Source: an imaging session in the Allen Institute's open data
# Fast motion quiets most inhibitory cells in a patch of visual cortex and recruits a small, deep ensemble

A strong stimulus ought to call up more inhibition, because cortex must hold its rising excitation in check. In this patch of mouse primary visual cortex, most inhibitory neurons did the reverse. They were most active when the screen was empty or nearly so. When a high-contrast grating raced across the screen, 83% of them became less active.

Thirty-six cells went firmly the other way. Nearly all lay more than 200 µm deep. They stayed strongly active for as long as the fast grating lasted, and they fluctuated together even when there was nothing to see. In this circuit the stimulus decides which inhibitory cells are active, and the mouse's movements raise the level of most of them.

## The circuit and the experiment

Cortical inhibitory neurons come in a few main families. Parvalbumin (PV) cells inhibit the cell bodies of excitatory neurons and tend to follow local activity. Somatostatin (SST) cells inhibit dendrites and other interneurons. VIP cells inhibit SST cells and are inhibited by them in return. Lamp5 cells are common near the surface.

In this six-month-old male mouse, the calcium indicator jGCaMP8s was targeted to all inhibitory families at once. The recording therefore surveys local inhibition broadly, but identifies no cell's family. It followed 559 cell bodies about 11 times a second, in a column 400 µm wide, at eight depths from 26 to 344 µm. That range runs from layer 1 to roughly the top of layer 4.

The head-fixed mouse watched passively for about an hour and ran 21% of the time. Striped gratings drifted in one of eight directions for 2 s, with 1 s of grey between them. In two blocks, contrast varied from 5% to 80% at a drift rate of 1 Hz. In two others, contrast stayed at 80% and the rate varied from 1 to 15 Hz. "Fast" here means 8 or 15 Hz, which is 200 or 375 degrees per second. Stripe width never changed, so speed and flicker rate rose together. Six minutes of grey divided the session, and 30 of the trials were blank. Stimulus timing and the order of conditions were recovered with the help of the cells' own responses.

Activity is given as ΔF/F, the percentage by which fluorescence exceeds a cell's baseline. Changes are given in percentage points.

## 1. Most inhibitory cells are turned down by strong gratings

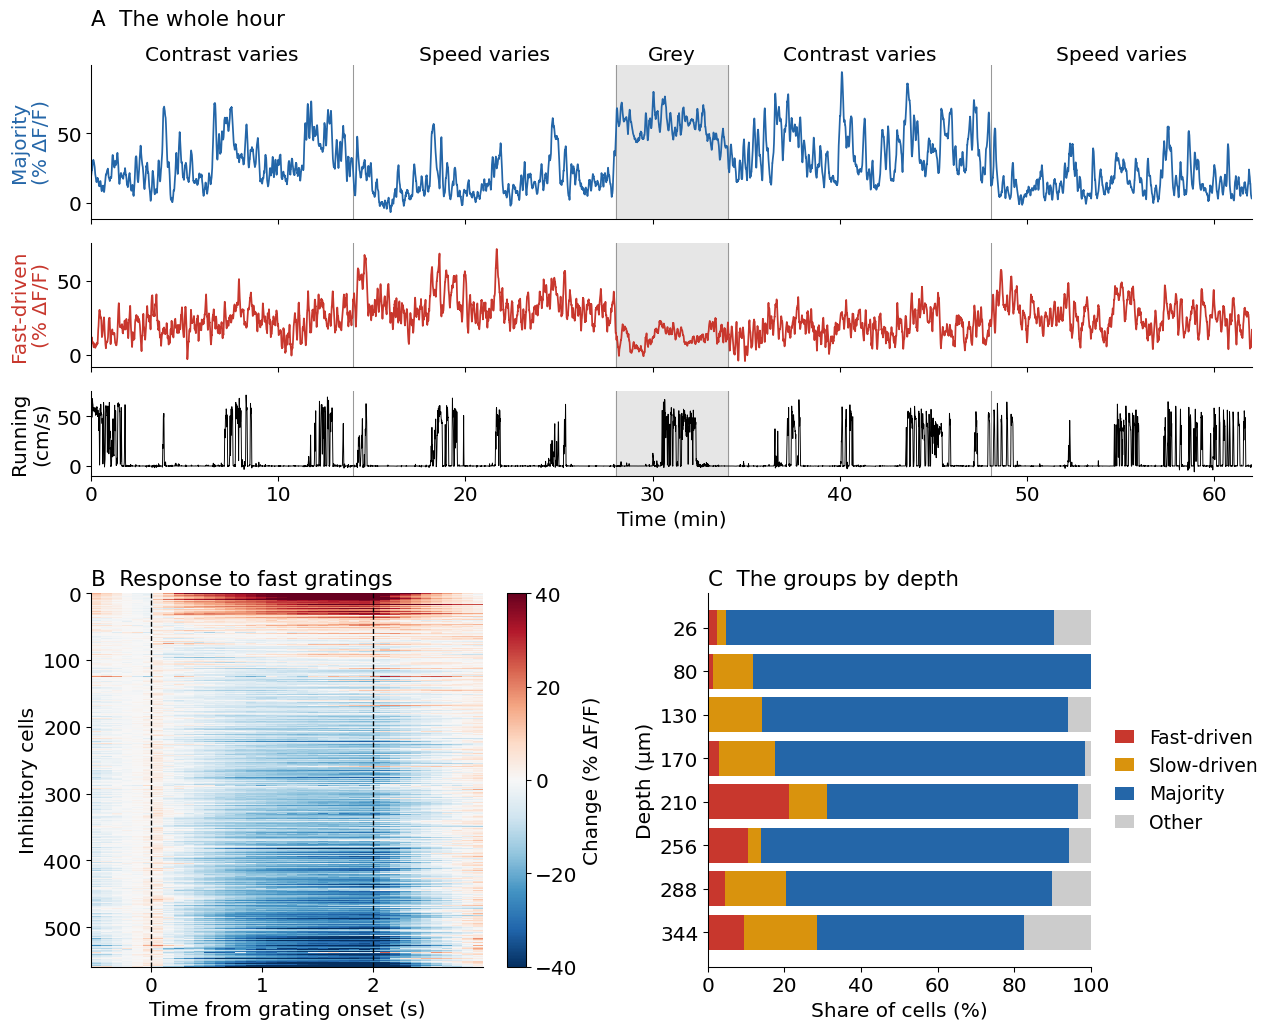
*A: two groups of cells, and running, across the hour. B: every cell's response to fast gratings in the second speed block, ordered by its response in the first. C: the groups at each depth.*

Fast gratings lowered the activity of 463 of the 559 cells. Forty-two of these were excited by slow gratings. The other 421, three quarters of all cells, are called the majority below. They were the largest group at every depth.

With the mouse still, the majority sat at 50% ΔF/F during the long grey period and at 1% during fast gratings. The typical cell lost almost a third of its own fluorescence, not counting background glow. The fall began within about 0.15 s of onset and was half complete by 0.6 s, a pace probably limited by how fast calcium clears. If the next grating failed to appear, the cells climbed back over about 3 s. Slow gratings acted more weakly, but even at 1 Hz full contrast held 66% of all cells below their level on blank trials.

The suppression did not depend on running. It measured about 19 points in the still mouse and 21 in the running mouse. A general dimming of the tissue does not explain it either. In 85% of majority cells the cell body dimmed more than the surrounding mesh of fibres, and some neighbours brightened at the same moment.

Other work shows that high-contrast gratings suppress VIP cells (Millman et al., 2020, eLife). The surprise is how many cells behave this way here. VIP cells are a minority of interneurons. In a study that identified cells by their genes, gratings also suppressed some Lamp5 cells, but responsive PV and SST cells were almost always excited (Bugeon et al., 2022, Nature). That study used brief, finer gratings at 2 Hz. The majority here is too large to be plausibly all VIP, so long, coarse, fast gratings probably suppress several families, perhaps including PV cells.

One possible mechanism is that the whole local network settles at a lower level, leaving interneurons with less excitation. Mouse visual cortex is known to be stabilised by inhibition, a regime in which inhibitory firing can move in counterintuitive directions (Sanzeni et al., 2020, eLife). Excitatory cells were not recorded here, so this remains an interpretation.

## 2. Faint gratings mostly let the majority recover

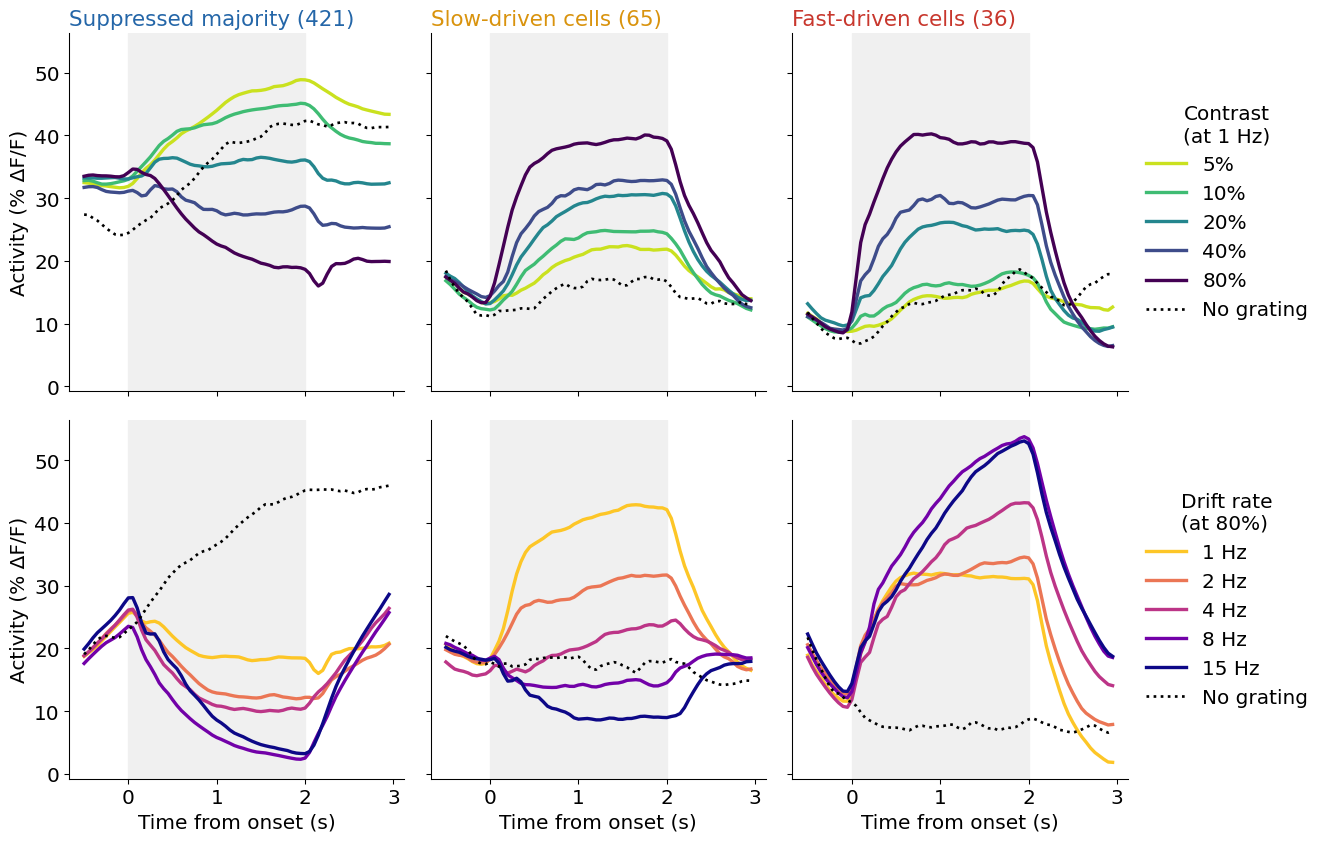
*Mean activity of three groups of cells as contrast (top) or drift rate (bottom) changes. Shading marks the grating. Dotted lines show blank trials.*

Contrast graded the majority smoothly. Their activity in the second half of a grating was 47%, 44%, 36%, 28% and 20% ΔF/F at contrasts of 5%, 10%, 20%, 40% and 80%. Of the 421 cells, 415 were less active at the highest contrast than at the lowest, although these trials played no part in defining the group.

At 5% contrast the majority rose by 15 points, which looks like a vigorous response to a barely visible pattern. But they also rose by 15 points on blank trials, which happened to start from a lower level. With starting level, previous contrast and running taken into account, the faintest grating added only 3 ± 3 points (mean ± standard error). Most of the apparent excitation was recovery from the stronger gratings that came before. On the same footing, clear suppression began at 20% contrast, which held the cells 9 points below blanks, and reached 25 points at 80%.

The faint gratings were not invisible to the circuit. About 10% of all cells responded more to 5% contrast than to a blank, and the majority dipped when a faint grating ended. With only 15 blanks in the contrast blocks, a small general drive could have been missed.

The cells that gratings excited showed the opposite relation, growing more active with each step in contrast. Millman and colleagues found a similar opposition between VIP and SST cells, with a changeover near 20% contrast. Mutual inhibition between those families could produce such a seesaw.

## 3. Speed selects between two excited minorities

Sixty-five cells (12%) were slow-driven, excited at 1–2 Hz without a clear rise to fast gratings. Nearly all preferred the slowest rate. They rose by 24 points at 1 Hz and fell by 10 at 15 Hz. They were equally common above and below 200 µm.

Thirty-six cells (6%) were fast-driven. They responded at every rate, but within the speed blocks about twice as strongly at 8 Hz (36 points) as at 1 Hz (18 points). Context mattered: among the fainter gratings of the contrast blocks, the same 1 Hz grating raised them by 30 points. The count is conservative, since it includes only cells that visibly brightened against a dimming background. A looser definition gives 57. The response was dependable: all 32 cells that qualified in the first speed block rose again in the second.

Fast-driven cells made up 11% of the cells at 210 µm and deeper (32 of 298), but only 1.5% of those above (4 of 261). They were densest at 210 µm, where they were one cell in five.

Their time course depended on speed. At 1 Hz their fluorescence reached half its response in 0.2 s and then held a plateau. With fast gratings it reached the same level by half a second, 17 points up, and then continued to 38 points by the end. This late climb was significant in 35 of the 36 cells. Much of it probably reflects accumulating calcium, which took about half a second to clear from these cells. Allowing for that lag, their estimated firing waned during a slow grating, but held steady or grew by up to about half during a fast one. Speed therefore acts mainly on how well the response is sustained.

My guess is that these are SST cells. SST cells favour high contrast and large stimuli, and running strengthens their responses to large stimuli (Dipoppa et al., 2018, Neuron). Running likewise raised the response of the fast-driven cells, from 31 to 46 points. Excitatory synapses onto SST cells also strengthen during repeated firing, which could keep a response from fading under rapid input. Release from inhibition, as the majority falls quiet, could do the same. A subset of PV cells remains a possible identity.

## 4. The fast-driven cells act together, but may not cause the suppression

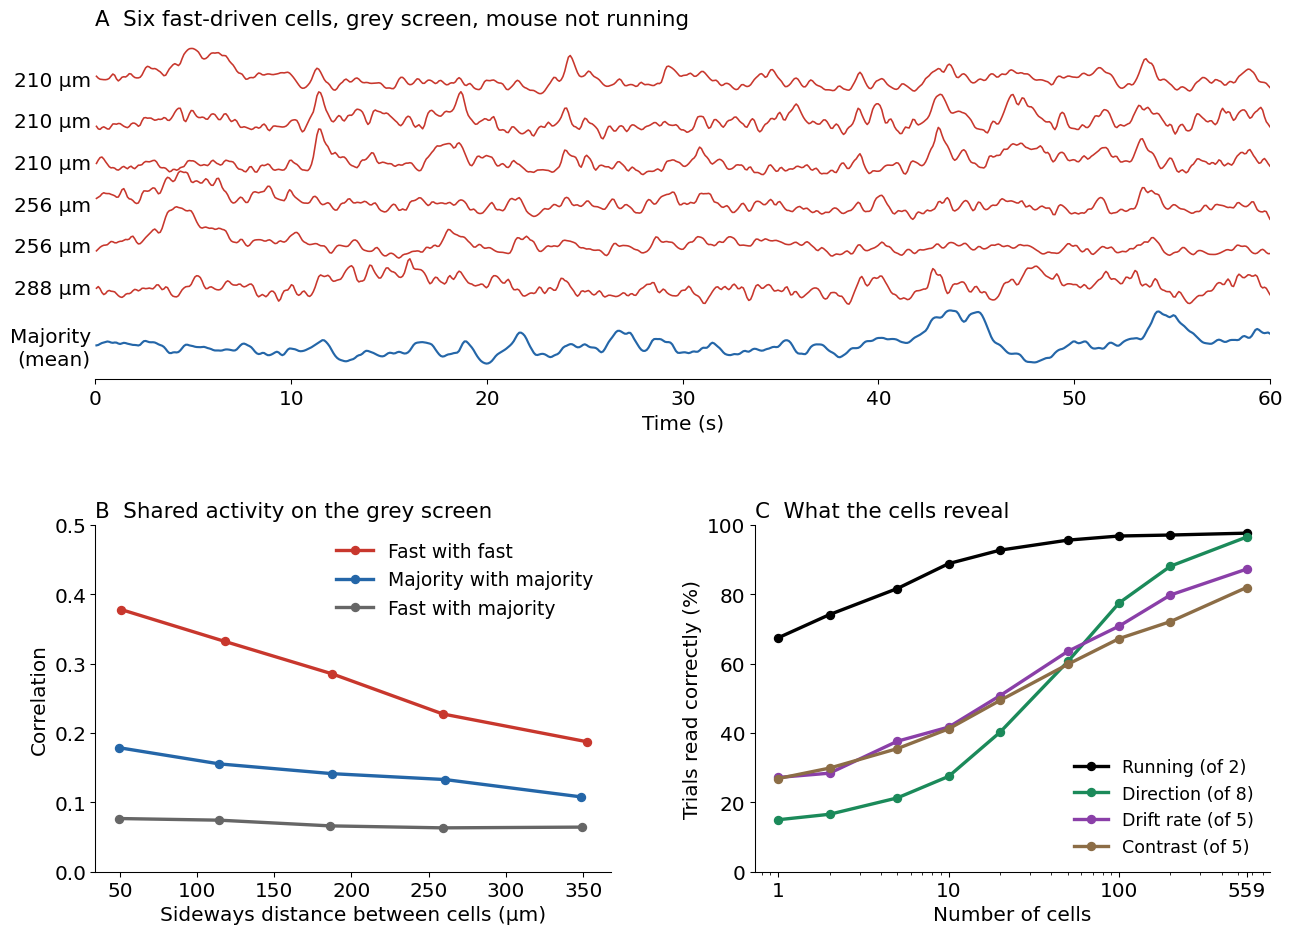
*A: spontaneous activity in six strongly fast-driven cells, each scaled to its own range. B: correlations among cells deeper than 200 µm in the resting mouse. C: how well held-out trials can be identified from random sets of cells.*

The deep fast-driven cells had more in common than a stimulus preference. On the grey screen, with the mouse still, their second-to-second fluctuations had an average pairwise correlation of 0.28. Majority cells at the same depths correlated at 0.14, and pairs drawn from the two groups at only 0.07. Background glow largely hides this difference: with it left in, the first two values were 0.43 and 0.39.

The surrounding fibres mostly echo the majority, so setting their signal aside entirely left that group, as expected, with a correlation below 0.03. The fast-driven cells kept 0.22. None of 1,000 random groups from the same depths exceeded 0.05. The fast-driven cells thus carry a signal of their own. They are not the only such group. About thirty mostly superficial majority cells, picked out in one half of the grey period, were about as tightly coupled in the other half.

Coupling among the fast-driven cells held between imaging planes and weakened with distance, from 0.35 within 100 µm to 0.21 beyond 250 µm. Pairs that far apart cannot be one cell seen twice. During fast gratings the ensemble moved together across the whole field: trial-to-trial variations correlated at about 0.5 for near and far pairs alike. Shared excitatory input could do this, as could electrical junctions, which commonly link interneurons of the same type.

It is tempting to conclude that this ensemble silences everyone else. But across repeats of the same fast grating, a larger rise in the ensemble did not bring a larger fall in the majority (correlation +0.08). Their absolute levels were only weakly opposed (−0.13). Shared arousal could mask an inhibitory link, yet even in complete stillness the levels were opposed in the first speed block (−0.42) and not in the second (+0.28).

The average responses point both ways. Across the 40 combinations of speed and direction, the majority followed the slow-driven cells (+0.91) more closely than it opposed the fast-driven ones (−0.49). That fits a loss of common excitation at high speeds. Across contrasts and directions, however, it opposed both the slow-driven cells (−0.59) and the fast-driven ones (−0.78), as direct inhibition would predict. Contrast and speed may quiet the majority by different routes.

## 5. Ten cells reveal running, while direction takes a hundred

Ten randomly chosen cells distinguished running from stillness with 89% accuracy, against a chance level of 50%. The direction of a strong, slow to moderate grating was spread more thinly. Twenty cells identified it on 40% of trials, 100 cells on 78% and all cells on 97%, against a chance level of 12.5%. All 19 errors in 545 trials named the exactly opposite direction, so on these trials the population never mistook the orientation of the stripes. Accuracy was 95% when only still trials were used.

The excited minorities carried far more of this information per cell. Thirty fast-driven cells reached 77% and thirty slow-driven cells 71%, whereas thirty majority cells reached 37%. Yet the typical fast-driven cell responded to all eight directions, about twice as strongly to its best as to its worst. Dependable differences between broadly tuned cells were enough.

The full population also identified drift rate on 87% of trials and contrast on 82%, where chance is 20%. Even at 5% contrast it gave the direction on 55% of trials.

Each interneuron probably inherits a bias from the excitatory cells it happens to sample, while movement signals push most cells the same way. The surrounding fibres alone gave direction on 80% of trials, so some of this information is shared across the neighbourhood. Eye movements that follow the stripes were not measured and could also contribute.

## 6. The majority signals the start of movement more than its speed

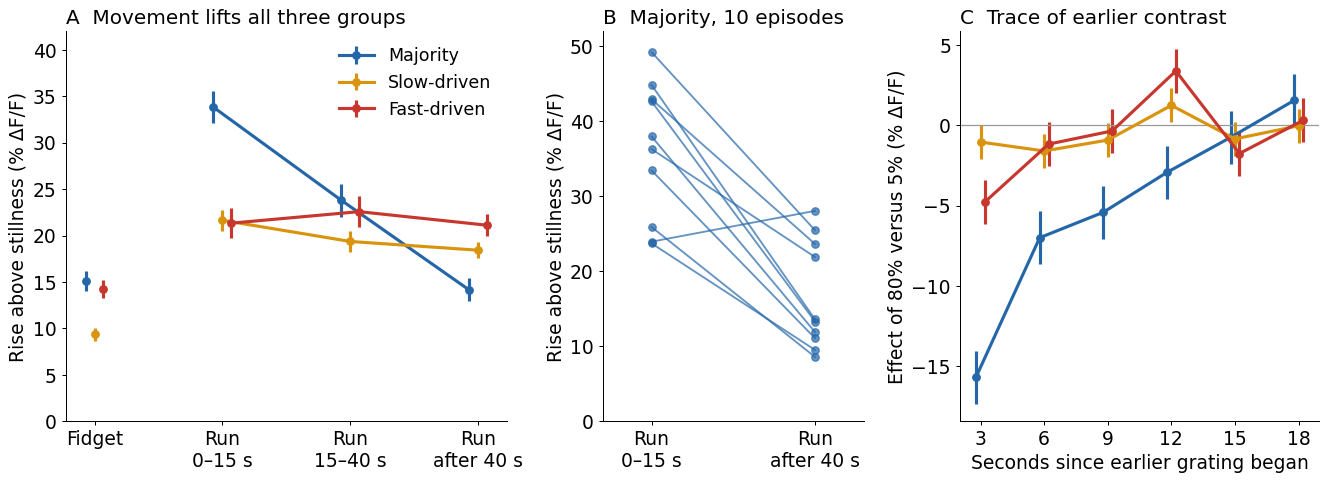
*A: activity above complete stillness, for matched stimuli, during fidgets and at three stages of a running episode. B: the majority's early and late activity within single episodes. C: the lingering effect of an earlier grating's contrast. Bars are standard errors across trials.*

Running raised activity in 80% of cells and lowered it in 9%. Unlike gratings, it pushed all three groups in the same direction. They differed in how long the push lasted.

When the mouse set off after at least 30 s without running, the majority rose 34 points above complete stillness in the first 15 s. More than 40 s into the same kind of stop-and-go episode, running lifted them by only 14. The mouse had not slowed: it averaged 29 cm/s early and 35 cm/s late. The fade appeared in 9 of the 10 episodes long enough to test. During gratings the fast-driven cells showed no fade, holding 21 points both early and late, and the slow-driven cells changed little, from 22 to 18. In the one long run on the grey screen, however, all three groups faded.

Very small movements were also effective. Fidgets that rocked the wheel at about 1 cm/s came with a rise of up to 15 points in the majority, comparable to that during late running at over thirty times the speed. Fidgets well away from any run still came with about 9. The majority therefore seems to report a change in arousal more than locomotion itself. A shift of the tissue under the microscope would hardly fade in one group while persisting, during the same gratings, in the cells between them.

Other work offers a candidate mechanism. Noradrenaline axons in cortex become active as walking begins and then decline, whereas acetylcholine axons stay active throughout (Reimer et al., 2016, Nature Communications). The majority may weight the transient signal more heavily, and the excited minorities the sustained one. This is a guess. No pupil or eye measurements were available, so arousal is inferred from the wheel alone.

## 7. Contrast leaves a trace for about ten seconds, but the hour changes little

The majority carried a memory of recent contrast. If the previous 1 Hz grating had been at 80% instead of 5%, their activity during the current one was 16 points lower. The gratings two and three trials back, which began 6 and 9 s earlier, still subtracted 7 and 5 points. By 15 s the effect was gone. Gratings yet to be shown had no effect, as expected of a real aftereffect. The fast-driven cells lost only 5 points after a strong grating, and the slow-driven cells about 1.

The majority thus reflects contrast averaged over the last several seconds, while the excited cells mostly report the present. Lingering calcium may contribute, but these same cells regained about 22 points within a second of a fast grating's end. Fast gratings suppressed them more deeply than slow ones, yet left no longer trace. Slow adaptation of their excitatory input is a plausible source of the long tail. This memory also explains why a faint grating, or none at all, looked like excitation in a stream of stronger ones.

Across the session the arrangement hardly changed. Between the two speed blocks, which began 34 minutes apart, the majority's response to fast gratings in the still mouse went from −19 to −18 points. The fast-driven response went from +31 to +32. Individual cells' responses correlated at 0.93 between the blocks, and the direction patterns of the first half identified 92% of trials in the second. The focus drifted by 5–9 µm over the hour without disturbing this order.

## What this patch of cortex suggests

This is one column in one mouse, and the three groups are defined by their responses, with no sharp border between the slow-driven cells and the majority. Calcium also says little about how much inhibition a cell delivers. A few strongly active cells could outweigh many quiet ones.

Within those limits, the inhibitory cells here are divided between two arrangements. A large, mixed population stays active when the scene is empty or faint, surges when the animal stirs, and withdraws for seconds after strong stimulation. Much smaller populations become active as contrast rises, and at high speeds the cells that rise belong mainly to one coordinated ensemble in the deeper part of the column. Identifying those 36 cells by their genes, and silencing them during fast motion, would show whether they cause the quiet around them or simply escape it.

